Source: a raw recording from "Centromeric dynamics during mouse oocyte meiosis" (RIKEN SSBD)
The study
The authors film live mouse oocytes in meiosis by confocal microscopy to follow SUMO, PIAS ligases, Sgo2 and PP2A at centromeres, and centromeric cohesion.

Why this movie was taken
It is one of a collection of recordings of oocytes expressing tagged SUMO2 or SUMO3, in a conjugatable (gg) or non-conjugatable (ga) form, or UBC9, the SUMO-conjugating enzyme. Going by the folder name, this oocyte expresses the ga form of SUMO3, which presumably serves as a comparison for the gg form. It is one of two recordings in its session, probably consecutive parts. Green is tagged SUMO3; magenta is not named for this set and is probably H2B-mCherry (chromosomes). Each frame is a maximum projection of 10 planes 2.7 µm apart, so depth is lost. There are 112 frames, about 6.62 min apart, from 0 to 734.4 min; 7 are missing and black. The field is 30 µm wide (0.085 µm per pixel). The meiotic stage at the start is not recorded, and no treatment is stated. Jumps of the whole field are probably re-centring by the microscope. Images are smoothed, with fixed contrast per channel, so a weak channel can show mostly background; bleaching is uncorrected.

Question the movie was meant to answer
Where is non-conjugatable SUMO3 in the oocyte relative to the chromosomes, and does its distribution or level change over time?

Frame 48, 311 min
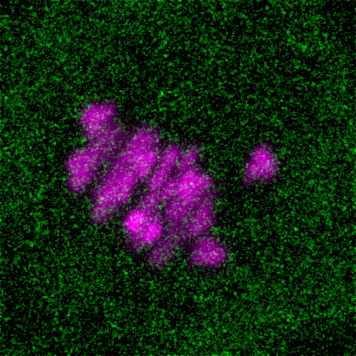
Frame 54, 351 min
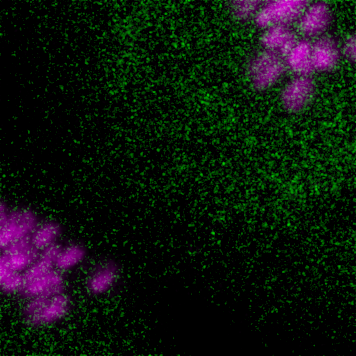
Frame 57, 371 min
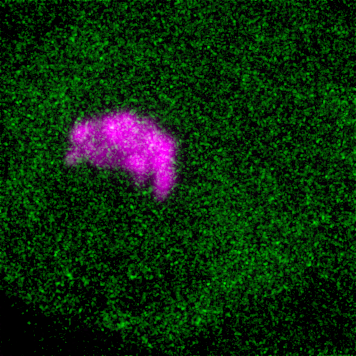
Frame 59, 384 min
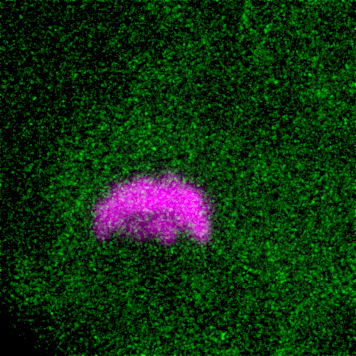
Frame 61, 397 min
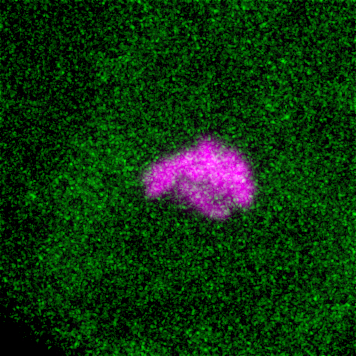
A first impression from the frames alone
Anaphase I begins within about one frame interval of a whole bivalent still lying off the plate, and that bivalent still appears to split evenly. Seen: a compact body stands clear of the band at 291 and 311 min and is still about 8 µm from its former neighbour at 331 min. The band opens at 337 min. By the notes' measurement the body carries a whole bivalent's share of H2B, and each set then carries one outlying body of about 2% on the same side. Established: mouse oocyte checkpoints tolerate a few misaligned chromosomes. Inference: the last bivalent either biorientated within minutes of separase activation or was cut while still off-centre. Its halves kept their sideways position through anaphase, so it was probably split at the spindle periphery and not from the plate centre.

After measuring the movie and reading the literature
Off-centre chromosome pair splits evenly at anaphase
In one mouse egg cell out of three filmed side-on, the first division began while one chromosome pair still sat several micrometres off the central plate, and that pair split into two about equal halves; its shape during the previous hour suggests, but does not prove, that it was already being pulled towards both spindle poles.

What cannot be tested comes first: no kinetochore, microtubule or checkpoint marker was filmed, and the movie is a projection, so attachment and its timing are inferred. The count is one bivalent in one oocyte, 1 of 3 seen side-on; a fourth is end-on.

Before the first meiotic division, paired homologous chromosomes (bivalents) normally gather midway between the poles. Here one did not, and the cell divided anyway. From 298 to 331 min a body lies 4.8 to 6.9 µm poleward of the centre of the others and 7.2-7.6 µm to the side. At 331 min it is 5.8 µm off (4.9 to 6.6 for other plausible axes), outside the 2-98% range of the rest. At 337 min the plate is opening and the body is drawn out to 5.0 µm along the spindle axis with two chromatin peaks. At 344 min each set has one outlying body, with 2.2% and 2.1% of the H2B signal. They are 20.8 µm apart; the sets are 20.4 µm apart. Their summed signal is only about 79% of the body's, which poor depth sampling may explain but which leaves exact conservation unshown.

The reader offered late biorientation or cutting off-centre. The second fits better. In 9 of 9 frames measured the body is a Y with its long axis at 53-63° (lowest contour) against a spindle axis of 57.5°, and it splits along that line. Outlying bodies in the SUMO3-gg oocyte L17 have the same shape (7 of 7 within 8°), and prometaphase bodies point more randomly. I infer that its homologues already faced opposite poles. Against this, no known mono-oriented bivalent was available for comparison, two other free bodies in this movie were off by 18° and 29°, and the body moved 1.9 µm equatorward in the last interval, so late correction stays possible.

Both halves kept axial offsets of the same sign (+3.9 and +3.4 µm). I tested whether whole sets move as blocks, and the other chromosomes do not show it clearly (r 0.26-0.45 here, -0.11 in L11), so this stays a remark on one bivalent. Projection could enlarge or reduce the offset, but hardly makes the same-sign offsets or the split; excerpting is not at fault, as no frame is missing here.

The biology is ordinary. PMC5665484 and PMC3898714 say that a few misaligned bivalents do not delay or disturb meiosis I. PMC12457643 describes weaker stretching at the outer equator. What is left as new is one shape history. The source paper was not found.

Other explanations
1. Mono-oriented until the last interval, then corrected within 6.6 min of separase action: about 15%. For: poleward drift from 2.8 to 6.9 µm over f44-f48, then return between f51 and f52. Against: the Y shape lay along the axis while the body drifted.

2. Merotelic or otherwise imperfect attachment at the margin, resolved in anaphase: about 10%. For: low stretch; merotely is favoured in the outer region when KIF11 is halved (PMC12457643). Against: the halves are as far apart as the sets (20.8 against 20.4 µm).

3. Projection makes a margin bivalent on a tilted or curved plate look off-axis: about 7% as a full explanation. For: 10 planes flattened; at an assumed axis of 64° the f51 margin is small. Against: the axial offset changed by 4 µm at a fixed sideways position, and both halves kept offsets of the same sign.

4. A single homologue, or outlying anaphase bodies from other bivalents: about 3%. For: the halves sum to only 4.4% against 6-7%. Against: two similar parts, and the split seen in place in f52.

5. An effect of the SUMO3-ga construct: not testable, because no uninjected oocyte is available; L11, with the same construct, aligns fully.

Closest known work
NEAREST OPENED: PMC5665484: says several misaligned bivalents have no impact on the timing of meiosis I, citing Lane et al. 2012, and lists other work on a checkpoint that does not respond to small numbers of non-bioriented bivalents. Same: anaphase with a misaligned bivalent. Left as new: only the shape history and in-view split of one such bivalent, not described in the passages read.

Lane et al. 2012 (Development 139:1947; not found in the search, not opened): its title says attachment, not bivalent alignment or tension, predicts APC activation.

PMC3898714 (opened): says the first division is unaffected by rare misaligned bivalents. Differs: tests univalents and chromatids.

PMC12457643 (opened): inner bivalents stretch earlier and show signs of stronger pull than outer ones (citing Takenouchi 2024); outer ones fail to biorient with reduced KIF11. Same: a less stretched marginal bivalent. Differs: the passages read do not follow an off-equator split.

PMC11423871 (opened): sideways repulsion of chromosomes in oocyte spindles; relevant to the sideways gap only.

PMC3220673 (opened): argues that about 8 kinetochores, or a single bivalent in an oocyte half, can keep the checkpoint on. Differs: oocyte halves, not misalignment.

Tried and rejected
Block movement of whole anaphase sets: weak or absent, so dropped as a general claim. The 53 profiles resemble the metaphase profile at r 0.63 (upper) and 0.31 (lower), too few bins to use. Lower threshold (0.06) in f53 merged the lower outlying body with its set, so 0.12 was used. Peak finding with strong smoothing in f52 gave one peak; lighter smoothing gave two. Dyad counting at 450-530 min: bodies overlap and leave the field, so ploidy is not claimed. The body was not traced before f42, because two compact bodies sit side by side at f38-41.

